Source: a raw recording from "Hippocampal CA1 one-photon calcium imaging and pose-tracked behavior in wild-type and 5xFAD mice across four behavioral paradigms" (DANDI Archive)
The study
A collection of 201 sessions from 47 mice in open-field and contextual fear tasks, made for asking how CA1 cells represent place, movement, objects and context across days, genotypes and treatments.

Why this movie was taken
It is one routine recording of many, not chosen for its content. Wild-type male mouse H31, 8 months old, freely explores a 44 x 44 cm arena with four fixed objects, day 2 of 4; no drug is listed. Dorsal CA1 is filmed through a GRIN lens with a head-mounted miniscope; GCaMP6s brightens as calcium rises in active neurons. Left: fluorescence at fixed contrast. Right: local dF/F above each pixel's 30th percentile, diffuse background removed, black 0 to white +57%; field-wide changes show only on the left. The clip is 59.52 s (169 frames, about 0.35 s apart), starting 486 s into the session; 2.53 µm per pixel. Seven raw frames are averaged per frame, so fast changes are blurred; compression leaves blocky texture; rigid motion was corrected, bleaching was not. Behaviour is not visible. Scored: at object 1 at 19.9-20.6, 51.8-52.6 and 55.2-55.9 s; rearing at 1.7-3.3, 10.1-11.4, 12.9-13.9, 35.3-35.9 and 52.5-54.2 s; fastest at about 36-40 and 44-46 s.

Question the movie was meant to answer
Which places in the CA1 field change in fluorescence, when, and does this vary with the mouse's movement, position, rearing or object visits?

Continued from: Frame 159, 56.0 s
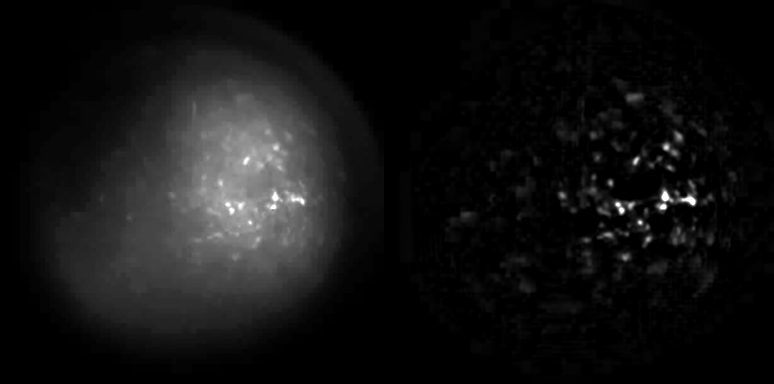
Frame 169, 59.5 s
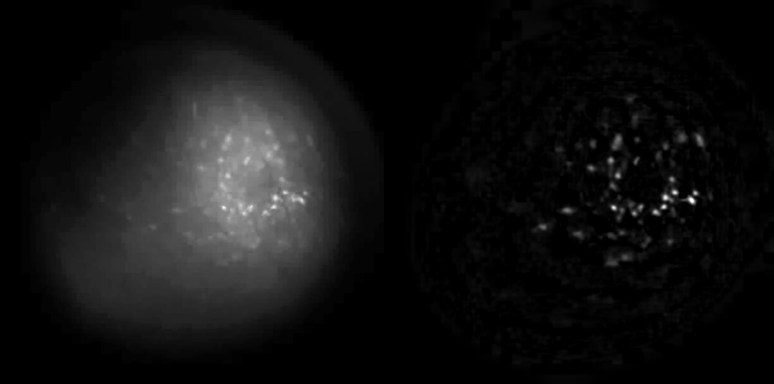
CA1 fires one more local burst just after the object 1 visit ends (55.9 s), then quiets. By 56.7 s the central cluster grows from a few bright cells to about six tightly packed ones, while a central cell above it and an isolated cell over 200 µm away brighten sharply. Such separated rises suggest shared input. The mouse averages only about 1 cm/s from 56 to 58 s, so entry into a new place is less likely than a burst tied to pausing beside the wall. The cluster dims from 57.4 s and the isolated cell after 58.1 s, both in place, as expected when calcium clears.

The outer-flank core outlasts them. Close neighbours brighten there by 57.7 s, so new firing probably prolongs its activity, but it too weakens by 59.5 s. Fluorescence across the field falls by about 7% over those last 2 s, a general dimming that accompanies the drop.

Across the minute, sparse groups keep replacing one another with no consistent lock to rearing, speed or object contact. Diffuse field-wide fluorescence, by contrast, tends to stand higher during rears. Place coding remains possible, but needs position data and repeated visits.

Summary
CA1 represented this minute of exploration with sparse sets of neurons that kept replacing one another; the active pattern lost most of its resemblance to itself within 5 s and all of it by 10 s. Input from CA3 and entorhinal cortex can drive pyramidal cells to burst. Calcium then enters, and GCaMP6s brightens quickly and fades over seconds. Dozens of foci were active at 0.0 s, and the set had changed by 3.5 s. About a dozen sites lit up around 8 s. Distant cells fired together at 12.8-13.5 s and again at 18.4-19.1 s, then were dimming at 20.9 s after object contact. A dense central cluster lit up at 22.3-22.7 s, with a 13% jump in fluorescence across the whole field, and waned unevenly. After a lull near 31 s, scattered cells were recruited by 34.0 s, before the rear and fast run. Flank cells re-fired at 36.5 s and others joined at 45.0 s, followed by separated sites at 48.2 s. A broad surge at 53.5-54.2 s partly persisted to about 56 s. A last cluster at 56.7 s faded, leaving weaker outer-flank and central activity at 59.5 s. Defocus probably matters mainly during the run, at about 39-41 s.

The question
The movie answers this partly. Where and when are fairly clear: compact sites change mainly in the better-labelled half of the field. Single cells show no consistent link with behaviour. Recruitment at 34.0 s precedes rearing, the 18.8 s peak precedes object contact, and the active set changes within the 36-40 s run. New activity is not significantly commoner during rears: the 53.5-54.2 s surge falls within one, the 35.3 s rear brought a weaker one, and three rears brought few new cells. In another recording of this mouse, almost still in a corner, cells also turn over and a strong surge occurs, so neither running nor rearing is required. Field-wide fluorescence does vary with behaviour: it averages about 4% above its local trend during the five rears, and a second wild-type mouse shows the same. It also rises without a rear, most of all at 22.7 s, and whether it reports neuropil activity or light changing with head posture cannot be told from one wavelength. Scored zones do not settle place coding: the cluster lit in the centre zone at 22-27 s did not return when the mouse was back there at 39-41 s, but a zone is far larger than a typical place field.

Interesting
First, the lower-edge cell, an upper cell about 250 µm away and a central cell about 140 µm from each tend to fire together (13 and 19 s), and the lower-edge and central cells again at 48.2 s without the upper one. Their traces match better than when shifted in time against each other. They might share inputs or have overlapping place fields. Confidence is moderate; the same test over the whole session, then against position, would settle it.

Second, one outer-flank cell stayed bright for most of 0-15 s, fell silent, then returned at exactly the same spot from 27.6 to about 39 s, and others there persisted from 54 to 59 s while most cells turned over. They could be place cells during a long stay in their fields, or interneurons. The persistence is fairly certain, the cause is not; position data, spike inference and a cell-type marker would help.

Third, more cells switched on at 22-23.4 s and 53-54.2 s than expected if cells fired independently. The first came as the mouse slowed to about 1 cm/s, which leaves room for a sharp-wave-ripple burst, but synchronous CA1 ensembles also occur outside ripples [PMC12517686]. Confidence in the clustering is moderate and in the cause low. Full-rate, motion-checked traces with simultaneous field-potential recording would separate these.

